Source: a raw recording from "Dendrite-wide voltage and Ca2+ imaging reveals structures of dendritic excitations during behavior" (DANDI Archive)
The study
The authors image voltage and calcium together across the dendritic trees of mouse hippocampal neurons during behaviour, to ask how electrical excitations and calcium signals are organised across dendrites.

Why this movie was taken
It is one of many recordings in the collection, not chosen for what it shows, and may be uneventful. Mouse C014 (male C57BL/6J, 107 days) expresses AAV-delivered Voltron2 (loaded with JF608) and GCaMP8m. Hippocampal CA2 is viewed from the side through an implanted prism on a one-photon spinning-disk microscope. The field holds dendrites of one or a few labelled neurons, with cell bodies where these lie in view. Only GCaMP8m is shown (brighter when calcium rises), not the 1 kHz voltage channel. Top: fluorescence, fixed contrast, gamma 0.7. Bottom: same field, dF/F against each pixel's 30th percentile in this clip, black -1% to white +62%, with slow fading divided out, light smoothing and dim pixels damped. Residual brain motion can briefly outline edges and specks. The clip is an excerpt of 200 frames, 0 to 57.52 s, about 0.29 s apart, each averaging 12 raw frames (about 41.5 Hz), so faster events are blurred. Rigid motion correction was applied. No usable behaviour or reward times; scale not recorded; the view may be rotated or mirrored.

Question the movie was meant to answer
Does calcium change in the labelled cell bodies and dendrites during this period, and if so when, where and how widely?

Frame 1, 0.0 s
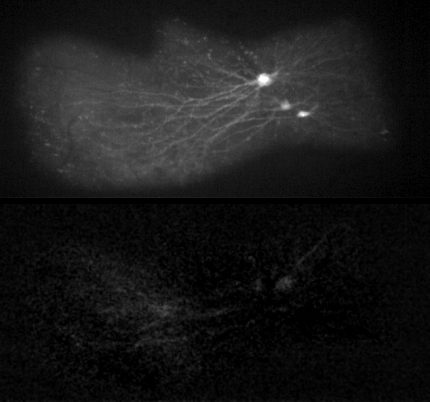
The labelled cells are hippocampal CA2 neurons, probably pyramidal cells. Three cell bodies stand out: one very bright and two smaller ones nearby. Long dendrites sweep from the group in one direction, probably the apical trees, and shorter processes leave the opposite side, probably basal. Dendrites collect synaptic input, and the soma and axon turn it into spikes. Calcium enters through voltage-gated channels when spikes invade the tree, and through NMDA receptors and local dendritic spikes when input is strong. GCaMP8m reports that calcium, so the spread of a rise can suggest whether a whole cell fired or only some branches were engaged. It does not show voltage directly, and bright resting fluorescence partly reflects expression level.

At the start the cells are mostly near their calcium baseline. The three bright somata show no clear rise across their bodies; a faint patch at one edge of the brightest may be residual motion. Calcium is modestly raised in a rounded patch just beside that soma, on the presumed basal side, with a thin process leading away. This may be a dimly labelled neighbour. A diffuse, weak elevation also covers part of the presumed apical field, following a few branches. One frame cannot say whether these signals are rising or decaying, or whether the diffuse part comes from out-of-focus neurites.

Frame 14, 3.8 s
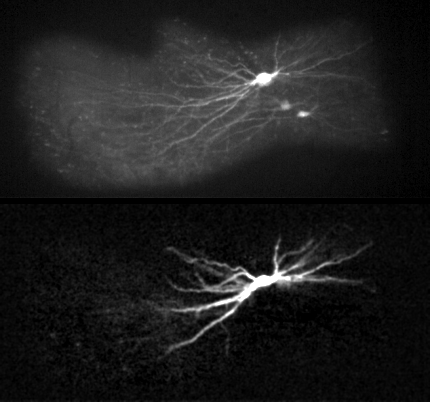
The brightest neuron has fired twice, probably a short burst of spikes each time. The first event begins at 0.3 s, when calcium fills the soma, basal dendrites and proximal apical branches, and one interval later, at 0.6 s, it has moved out along the apical branches into the distal field. The second begins at 3.5 s and strengthens at 3.8 s. Between them the soma falls to a residue by 1.2 s and near baseline by 1.7 s, so entry is brief and clearance quick.

This spread suggests spikes backpropagating from the soma and opening voltage-gated calcium channels. The late distal signal fits later spikes of a burst invading farther, or distal input joining in. The second event is stronger near the soma but fades partway out. In CA1, backpropagating spikes often weaken at distal branches, so distal invasion may vary here too.

At 2.0 s, with that soma quiet, several distal apical branches light together along a course this neuron's events do not follow. This is probably another cell's tree, or part of one.

The two smaller bright somata stay quiet. The dim patch and its process remain weakly raised while the active cell is silent, which supports a separate neighbour.

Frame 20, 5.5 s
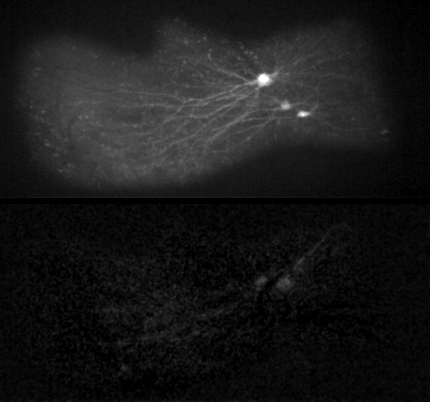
The active neuron is clearing calcium after its burst, and its thin dendrites recover before its soma. Its dendritic signal is still strong at 4.0 s, but by 4.3 s only the soma and short proximal apical segments remain bright, and the soma fades gradually to a faint residue by 5.5 s. Thin branches have more membrane per volume, so pumps and exchangers probably empty them faster. The faint patch at the soma edge at the start, which I put down to motion, may have been a similar residue.

At 4.6 s a few branches in the presumed apical field brighten while that soma is declining, then fade by 4.9 s; a weaker set appears at 5.2 s. With no new somatic rise in the active cell, these could be local dendritic events, or activity in another cell's overlapping branches; motion could explain the weaker one.

The dim neighbour and its process stay weakly raised, and the two smaller somata stay quiet.

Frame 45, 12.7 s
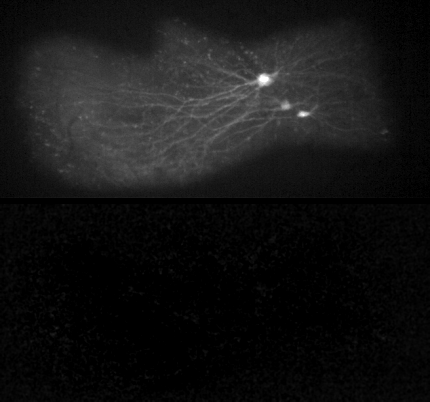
The brightest neuron stays silent at its soma while whole groups of presumed apical branches carry calcium. Two groups recur. One is a fan of long branches that narrows to a stem running back toward the bright soma and the dim neighbour, clearest at 5.8 s and from 6.9 to 7.8 s. The other is a fork-shaped tree whose branches meet farther out, with all its limbs lit together at 6.9 s and again from 9.2 to 11.0 s, most strongly at 9.5 s. Both are lit at 9.0 s.

Branches that rise and fall together and join at one stem suggest activity shared across one cell's apical tree rather than single synaptic sites. No bright soma rises with them, and the fork does not follow the branches filled at 3.8 s, so its parent may be a dim or out-of-focus cell, or a tree firing without its soma. In CA2 slices, entorhinal input triggers local dendritic sodium spikes that do not require NMDA receptors (PMC4270080), so isolated distal spikes are plausible. The surrounding structures keep their position and sharpness, so a focus shift is unlikely.

The dim neighbour recovers slowly: its process fades first, and its body is near baseline by about 9 s.

The field is quiet from 11.3 s except at 12.4 s, when the fork lights briefly. It is quiet again at 12.7 s, and the two smaller somata show no clear rise.

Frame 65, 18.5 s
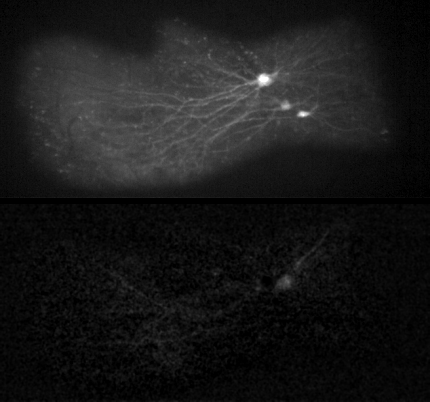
The dim neighbour beside the brightest soma has become active again, in a series of small pulses. Its calcium is barely raised at 13.6 s and near baseline by 14.2 s. It rises at 15.6 to 15.9 s, again at 16.8 s, falls back at about 17.5 s, and reaches its largest level at 18.2 s, still well below the bright neuron's bursts. Its long, straight process, probably a basal dendrite, is clear at 17.9 and 18.5 s. Separate pulses suggest repeated sparse spiking rather than one steady elevation.

Weak, diffuse calcium builds over the presumed apical field from about 16.5 s, and it rises and falls with the neighbour. A few thin branches stand out at 16.8 and 17.9 s. The brightest soma meanwhile stays at or below baseline, so spikes from that cell are an unlikely source. The same pairing was present at 0 s, so part of the apical signal probably belongs to the neighbour's overlapping tree or to out-of-focus cells active with it. The fork-shaped set of branches seen earlier does not track the neighbour.

Earlier, a short distal stretch lights alone at 14.2 s. The smaller soma nearest the brightest one remains quiet; the farther one is barely above its baseline.

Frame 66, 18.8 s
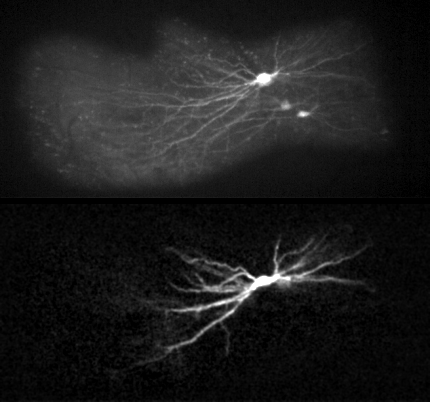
The brightest neuron has fired again after about 15 s of somatic silence, its third clear whole-cell event. Within one frame interval, calcium goes from below baseline to the top of the display range in the soma. It also fills the basal dendrites, the short branches on the apical side and two main apical dendrites. A rise this fast and widespread probably reflects a burst of spikes backpropagating from the soma and opening voltage-gated channels, although strong synaptic input may add calcium through NMDA receptors. Averaging hides the order of invasion.

As at 3.8 s, the apical signal weakens with distance: one main branch carries it farther than the other, and the distal field stays weak. Spike attenuation could explain this, as could branches leaving focus.

The neighbour remains faintly raised beside the soma, but its process now overlaps active basal branches, so ownership is less certain. The two smaller somata stay quiet, so this is not a field-wide event.

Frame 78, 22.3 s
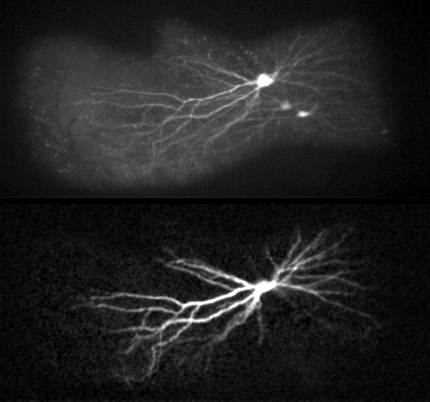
Two overlapping neurons now seem to be firing in turn. The cell active at 18.8 s is clearing by 19.4 s, when only its soma and trunk bases stand out. It fires again at 20.2 s, filling the same soma, basal and proximal apical branches, and one interval later, at 20.5 s, calcium reaches much farther into the apical tree and its side branches. This repeats the delayed distal arrival seen between 0.3 and 0.6 s. The tree is still lit at 20.8 s, and the soma keeps more calcium at 21.1 s than it did at 19.4 s. A longer burst, with later spikes invading farther or coinciding with distal input, could explain both.

By 22.3 s a different set of apical and basal dendrites is lit, meeting at a soma shifted by about half a cell body, while the earlier set is largely dark. This probably marks a second neuron whose soma overlaps the first; a focus shift is less likely because the two smaller somata hold position and sharpness. The single "brightest neuron" of my earlier notes is therefore probably two cells.

The dim neighbour's body stays weakly raised through 21.7 s. The smaller soma nearest the bright one is quiet, while the farther one has crept up by a few percent without a transient.

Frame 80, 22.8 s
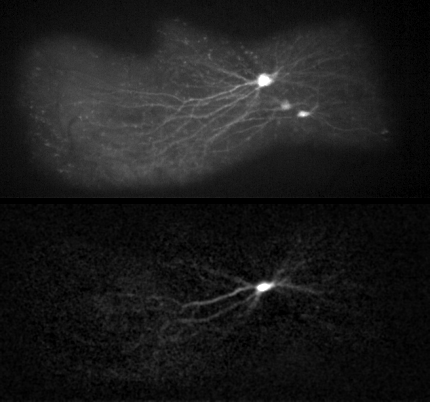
The neuron that fired at 22.3 s is now clearing its calcium, with no sign of renewed spiking. Its tree is still well outlined at 22.5 s, but the distal apical tips and finest basal branches have already dimmed. By 22.8 s these are almost gone, leaving a bright soma, two fading main apical trunks and faint proximal basal stubs.

This gradient repeats the recovery after 3.8 s and fits faster extrusion from thin branches, which have more membrane per volume. Thin branches may also have started from a smaller rise, and display saturation hides the early decline in the soma and trunks. No branch stays bright after its neighbours fade, so there is no evidence here of a sustained local dendritic event.

The overlapping tree seen at 20.5 s does not light up again, so this interval adds little to the two-cell interpretation. The dim neighbour is not clearly raised. The smaller soma nearest the bright cells remains quiet, and the farther one holds its slight elevation without joining in.

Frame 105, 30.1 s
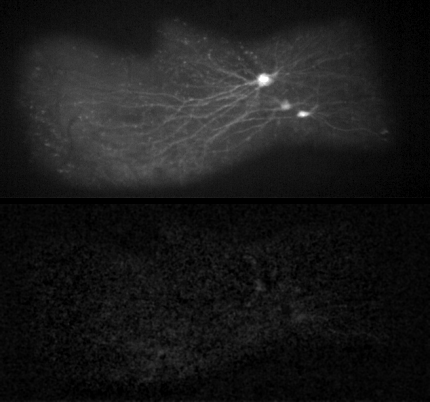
The first of the two overlapping bright neurons fires again at 26.0 s. Calcium fills its soma, basal dendrites, short apical-side branches and two main trunks, as at 18.8 s, and the distal apical field again stays weak. By 26.3 s the dendrites are fading, and by 26.6 s mainly the soma is bright. The second cell, active at 22.3 s, had cleared slowly to a residue by 24.0 s.

After this burst, calcium appears in apical dendrites without a somatic rise. A fan of long branches is lit from 27.2 s and flickers up and down to 29.5 s, strongest at 28.3, 28.9 and 29.5 s, while the bright soma falls back to baseline. Its branches narrow to a stem leading toward the bright soma and the dim neighbour. The same fan was lit at 24.6 s and at 5.8 s, so it is a real tree activated repeatedly. Shared distal input or dendritic spikes, or spiking in the dim neighbour if the tree is its own, could explain it. A focus shift is unlikely, because nearby structures keep their sharpness. All is dim by 30.1 s.

The dim neighbour and its process are raised at 24.0 and 25.7 s, then weaken. The smaller soma farther toward the basal side continues a slow climb, now matching its own outline.

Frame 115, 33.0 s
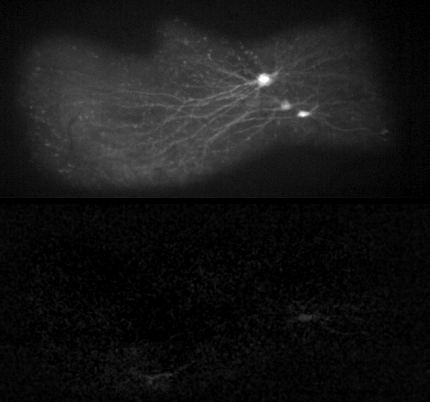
The smaller soma farther toward the basal side holds a low calcium elevation, while the brightest soma stays at or below baseline. The signal matches the soma's elongated body throughout and persists to 33.0 s, when faint processes on the basal side can also be followed. It has climbed gradually over some 15 s and is nearly level here. The soma's fluorescence itself has risen by about a tenth while the cells around it have not, and it keeps its width and position, so focus drift or uneven fading is unlikely. Such a weak, sustained rise could reflect sparse spiking or steady synaptic drive rather than a burst, though slow indicator or resting-fluorescence changes in this one cell remain possible.

In the presumed apical field, calcium rises briefly in different short stretches: a long branch of the earlier fan at 30.6 s, and a spot on another branch plus a distal segment at 32.1 s. The distal segment is gone at 32.4 s and returns longer, with a side branch, at 33.0 s. Recurrence at one site makes chance noise less likely and favours repeated local input or dendritic spikes, but its parent cell is unclear.

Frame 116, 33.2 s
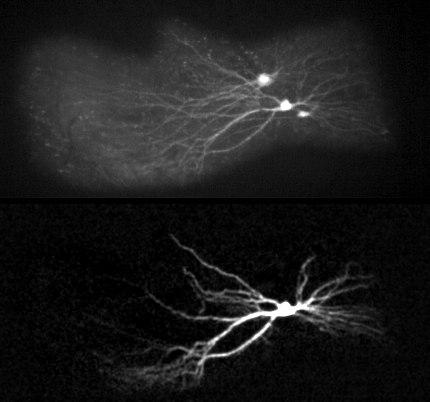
The smaller neuron nearest the brightest soma, silent until now, has fired strongly. Within one frame interval, calcium goes from no clear elevation to display saturation in its soma and proximal apical trunks. The rise fills several long oblique branches and the basal fan, and reaches a weaker distal tuft. The soma also brightens plainly in the raw fluorescence, so the rise is not just an effect of its dim baseline.

Such fast, whole-tree entry fits a burst of backpropagating spikes, perhaps a complex-spike burst with a dendritic plateau, opening voltage-gated channels, with NMDA receptors possibly adding calcium. Averaging hides where it began. The fading toward the tips suggests spike attenuation or branches leaving focus.

The distal segment active at 33.0 s lies in the region this tuft now occupies, so it may belong to this cell and reflect input preceding the burst, though overlap prevents certainty. The brightest soma stays dark, and the farther small soma shows no matching surge, so firing is not shared across the group.

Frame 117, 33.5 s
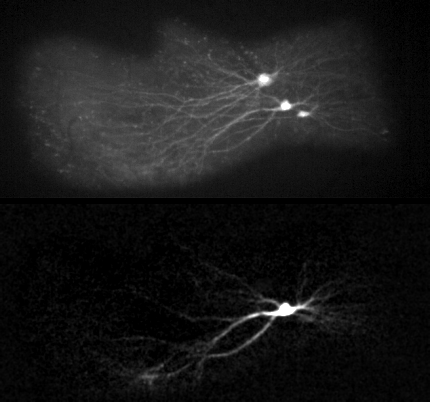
The neuron that fired at 33.2 s is already clearing its calcium, starting with its thinnest branches. Within one frame interval the oblique dendrites and basal fan drop from bright to faint traces. The two thick proximal apical trunks dim but stay well outlined, and the soma remains at display saturation, which hides any early decline there. This pattern, now in a different cell, fits faster extrusion and a smaller calcium load in thin branches, and suggests the burst was brief.

One distal apical stretch breaks the gradient: it brightens more than twofold while most of the tuft around it fades, and a thin branch above it emerges as well. Simple decay from a backpropagated burst would not brighten it. Both lie on the fork-shaped tree that lit repeatedly between 2 and 12 s while this soma was silent, so they may belong to another cell rather than to this neuron's tuft. The two trees overlap here, so a dendritic spike or synaptic input in this neuron's own tuft remains possible.

The brightest soma stays dark.

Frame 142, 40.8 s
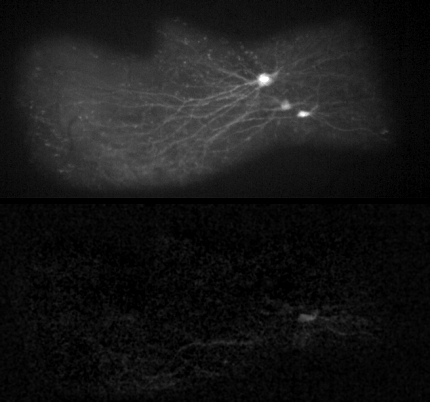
A dim neuron hidden until now fires just on the apical side of the cell that burst at 33.2 s. After a weak rise at 34.4 s, at 35.0 s calcium fills its elongated soma, two apical limbs, shorter apical-side branches and some basal processes, and is nearly gone by 35.6 s. It fires again more weakly at 40.2 s, building from 39.9 s and gone within a frame or two. Its touching neighbour keeps decaying through the first event, so these are separate cells. Rapid filling of a whole tree suggests one or a few backpropagating spikes.

The neuron that fired at 33.2 s returns almost to rest: its soma has dropped from saturation to a modest signal by 34.7 s and to a residue by 35.8 s.

The distal apical stretch noted at 33.5 s fades by 34.4 s, returns at 34.7 s, vanishes at 35.0 s and returns at 35.8 s, each return together with a separate upper branch of the fork-shaped tree. This is repeated entry, not slow clearance, and favours renewed dendritic events, possibly in another cell. Both are gone by 37.0 s.

The farther small neuron continues its slow climb, with its basal processes traceable by 40.8 s. A long apical branch brightens then, but its connection to a soma is not visible.

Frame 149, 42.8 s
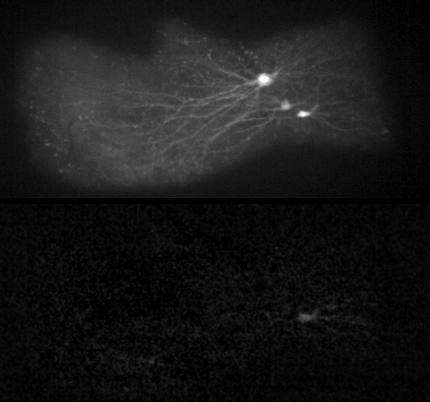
The farther small neuron holds its low calcium elevation through to 42.8 s, while no soma in the group fires a visible burst. Its soma hardly changes over these two seconds and its basal processes stay faintly traceable. Thin dendrites elsewhere in this field cleared calcium within a second, so a real elevation this long would need continuing entry, probably from sparse spiking or steady synaptic drive. The cells around it keep their sharpness and do not brighten with it, which argues against focus drift.

Calcium in the apical field is briefer and more local. The long branch lit at 40.8 s is almost dark by 41.0 s, when a curved, more distal stretch stands out; part of it persists at 41.3 s and is gone by 41.6 s. Local synaptic input or a dendritic spike could explain this. The small neuron's soma does not change with these signals, which weakens my suggestion that the long branch belongs to it. Only faint traces follow, including a weak long stretch at 41.9 s.

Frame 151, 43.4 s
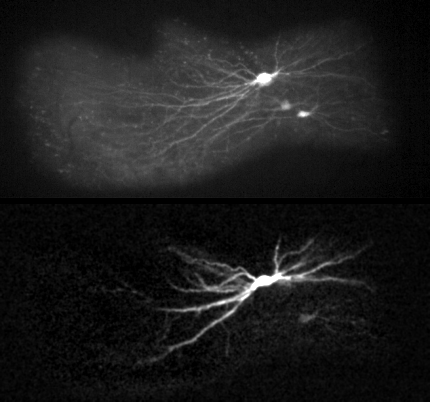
The brightest neuron has fired again after about 17 s without a large burst. Calcium floods its soma, basal dendrites, short apical-side branches and two main apical trunks by 43.1 s, then climbs further in almost all of them by 43.4 s. This branch set resembles the one lit at 18.8 s, so it is probably the same one of the two suspected overlapping cells. GCaMP8m responds quickly, so the two-step rise suggests either spiking that continued or a burst that began late in the first averaged frame.

At 43.1 s the soma's centre is dimmer than its rim, as it was at the weaker onset at 0.3 s, and by 43.4 s the whole soma is saturated. Calcium enters through the membrane and may take longer to load a thick cell body, although a nucleus with little indicator, or high resting fluorescence from the overlapping cell, could also dim the centre.

The distal apical field again stays weak apart from a thin, beaded stretch, as expected if backpropagating spikes attenuate or branches leave focus. The farther small neuron keeps its low elevation without joining in.

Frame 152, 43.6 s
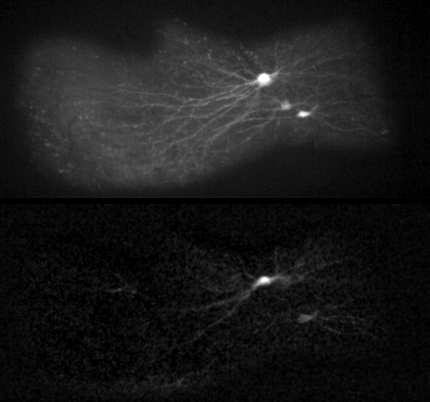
The brightest neuron has stopped bursting and is clearing calcium very quickly. In one frame interval its basal dendrites and short apical-side branches fall from bright to barely visible, and the two main apical trunks become faint streaks. Such a fall leaves little room for continued spiking into this frame, so the two-step rise at 43.1 to 43.4 s reflects a short burst rather than prolonged firing.

The soma now keeps calcium best at its centre, while its edges and the trunk bases have dimmed. At 43.1 s the centre lagged the rim, so loading late and emptying late fits calcium entering and leaving across the membrane, with the core or nucleus equilibrating slowly; greater thickness at the centre could also contribute.

A short distal apical stretch remains visible although the trunks have faded, perhaps from local synaptic entry, but its parent cell is unclear. The farther small neuron and its basal processes look slightly clearer, without a burst.

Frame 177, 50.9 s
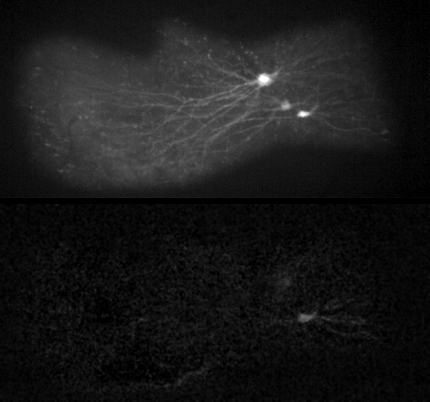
The brightest neuron returns to rest after its burst, then has one small whole-tree event. Its soma and dendrites are near baseline by 44.8 s. At 48.6 s a weak, blurred rise covers its soma and proximal branches, and at 48.8 s calcium outlines the soma, basal dendrites and both apical trunks, with weak signal reaching distal branches. It is gone by 49.1 s. A small rise shared by soma and tree and cleared this fast looks like one or a few spikes, or an overlapping cell slightly out of focus.

Apical dendrites are active without a somatic burst. A thin dendrite along the margin of the apical field stays lit from 43.9 to about 45.7 s and returns weakly at 47.1 and 48.3 s. The long branch of the recurrent fan lights at 44.8 s and, with several companions, at 50.6 s, when the dim neighbour's body is also faintly raised; this pairing fits a shared parent. Distal input, dendritic spikes or dim cells could produce such events.

The farther small neuron's soma and basal fan keep climbing without any burst. Its fluorescence has risen by nearly a fifth while the surroundings have slightly faded, and its outline is unchanged. Sparse spiking, steady drive or a slow resting change in that cell therefore fits better than focus drift or uneven fading.

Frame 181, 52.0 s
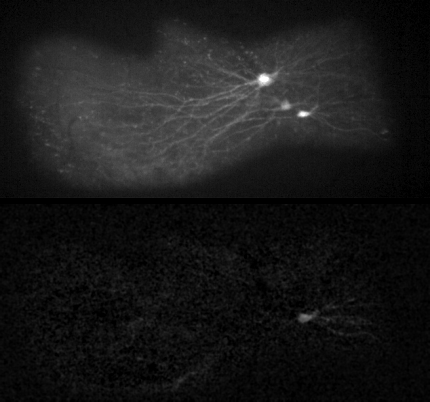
No labelled neuron fires a visible burst here, and most of the field stays near its calcium baseline. The dim neighbour's faint elevation at 50.9 s is gone by 51.2 s, too brief and weak to interpret alone.

The farther small neuron keeps an almost constant signal in its soma and basal fan throughout. Holding calcium this steady would need continuing entry balanced by extrusion, as with regular low-rate spiking or tonic synaptic drive. The lack of separate rises and decays gives no direct support for spiking, so a slow change in this cell's resting fluorescence remains possible.

A stretch along the margin of the presumed apical field is faintly raised at 50.9 s, absent by 51.2 to 51.7 s, and back at 52.0 s together with weak, diffuse apical brightening. It follows the thin dendrite that was lit more strongly from 43.9 to 45.7 s. The tissue around it holds position and sharpness, so repeated input to one dendrite, or its parent cell firing weakly, is a better explanation than movement.

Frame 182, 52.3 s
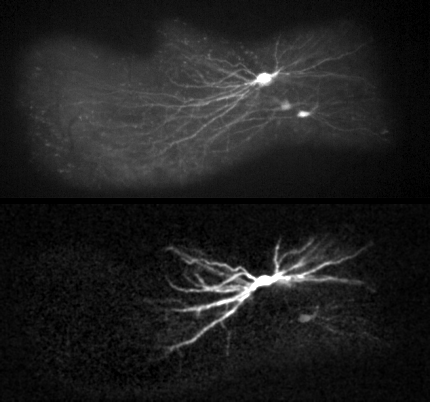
The brightest neuron has fired again, about 9 s after its last large burst. Within one frame interval, calcium goes from baseline or below to display saturation in its soma, both main apical trunks and the proximal basal stems. It also fills the short apical-side branches, most of the basal fan and a thin side branch off one trunk. The raw fluorescence brightens along the same branches, so this is real entry, probably through voltage-gated channels opened by a backpropagating burst. The branch set matches 18.8 and 43.4 s, pointing to the same one of the two suspected overlapping cells.

Calcium again fades partway out along both trunks and the distal apical field stays dark. That repeatability suggests either consistent spike attenuation or branches leaving focus at the same place.

The farther small neuron keeps its low signal without a surge, so firing is not shared. The marginal apical stretch from 52.0 s has faded within one interval and does not join the burst, so it probably belongs to another cell.

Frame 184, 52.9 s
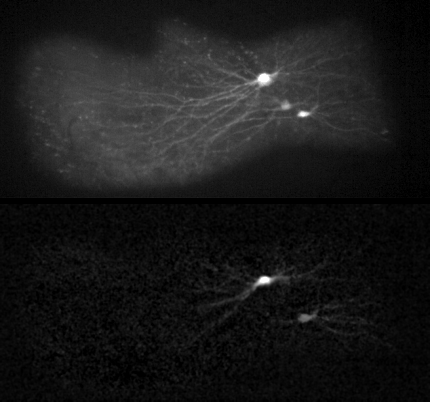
The brightest neuron is clearing the calcium from its burst in two steps, slow then fast. At 52.6 s its soma and proximal stems are still saturated, and both apical trunks and the basal dendrites are dimmer but well outlined; by 52.9 s only the soma is bright, with faint trunk bases. Thin branches below saturation also lose proportionally less in the first step, so a few more spikes probably added calcium early in the 52.6 s frame. The later collapse matches the fast clearance at 43.6 s.

As the proximal tree dims at 52.6 s, faint calcium appears farther out, in a long thin apical branch and in distal stretches beyond the lower trunk, and is gone by 52.9 s. The long branch follows the fan seen at 28.9 s and may belong to another cell. In the stretches beyond the trunk, distal synaptic input, local dendritic spikes or late spikes invading farther could explain the delay, as at 0.6 and 20.5 s.

The farther small neuron's basal processes look clearer at 52.9 s without a surge, so its elevation remains independent of this burst.

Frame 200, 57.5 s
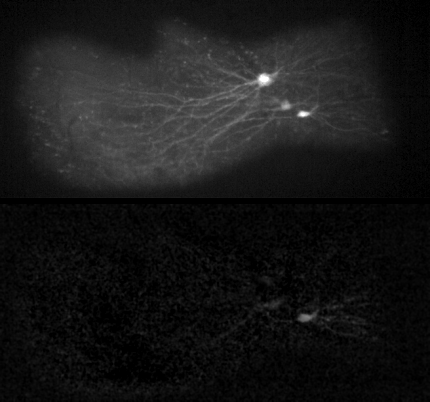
The brightest neuron has finished clearing its burst, and near the end the dim neuron on the apical side of the nearest small cell fires once more. At 57.2 s calcium fills its elongated soma and two apical limbs in a single frame, about half as strongly as at 35.0 s. By 57.5 s only a fading patch at the soma and a faint limb remain. This third event in the same branch set suggests a few backpropagating spikes, cleared within a few tenths of a second.

The brightest neuron's dendrites are dark by 53.8 s, and its somatic residue is nearly gone by 54.3 s, in the same order as before.

At 54.3 to 54.6 s a thin distal apical stretch carries calcium while no soma fires, and it is almost gone by 54.9 s. At 56.9 s a long apical branch lights just before the dim neuron's event. Both fit local input or dendritic spikes, though their parent cells are unknown. That long branch resembles the one lit at 40.8 s, soon after the same neuron's previous event, so a link is possible but untraced.

The farther small neuron keeps its raised signal to the end without a discrete transient.

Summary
Hippocampal CA2 neurons gather synaptic input on long dendrites and convert it to spikes near the soma. Spikes spreading back into the tree probably open calcium channels, which would explain why GCaMP8m brightens in soma and dendrites together. The brightest soma is probably two overlapping cells. One has large whole-cell events starting at 0.3, 3.5, 18.8, 20.2, 26.0, 43.1 and 52.3 s and a small one at 48.8 s; the other fires at 22.3 s. The small neuron nearest them has a single strong event at 33.2 s, and a dim cell touching it fires at 35.0, 40.2 and 57.2 s. None of these events is shared across the group. Each rise takes one or two frames, then calcium usually leaves thin branches within about a second while the soma lags. Between bursts, groups of apical branches light together without a bright soma: a fan (5.8, 28.9, 50.6 s) and a fork-shaped tree (2.0, 9.5, 12.4, 34.7 s). The farther small neuron shows no burst, but its soma and basal fan brighten slowly from about 16 s to the end.

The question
Yes, calcium changes in labelled somata and dendrites, and the movie answers this clearly for the large events. At 18.8 s it fills the bright cell's soma, basal dendrites and proximal apical tree, weakening distally, while 33.2 s shows the nearest small neuron filling its soma, obliques and basal fan and reaching a weaker tuft. The 12.7 s frame shows the quieter state. The answer is partial for the apical groups, which recur in the same branches and are not explained by movement, but cannot be assigned to a soma; the fan tracks the dim neighbour and may be its tree. The farther neuron's fluorescence rises by nearly a fifth while its surroundings do not, which argues against focus drift or fading, but without discrete events it is not proof of spiking. Averaging hides where events begin.

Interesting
1. The apical reach of calcium varies between bursts of one bright cell, and distal branches fill one frame after the proximal tree at 0.6 and 20.5 s, whereas 26.0 s stays proximal. Later spikes of a longer burst, or coincident distal input, could set this. The delay is clear, the cause uncertain. The matching voltage recording could count spikes per event and compare trunk with tuft.

2. The fork-shaped tree lights repeatedly with no bright soma, and one of its stretches brightens again and again after the 33.2 s burst (33.5, 34.7, 35.8 s). CA2 dendrites can fire local sodium spikes (PMC4270080), so this may be dendritic spiking; a dim parent cell would explain it equally well. Confidence in the recurrence is high and in ownership low. Local voltage and tracing in a z-stack would test it.

3. The farther small neuron's slow rise could mean tonic drive, sparse spiking, declining calcium extrusion or a change in resting fluorescence. That it is specific to this cell is well supported; its cause is not. Its somatic spike rate and a calcium-insensitive reference signal in the same cell would decide.

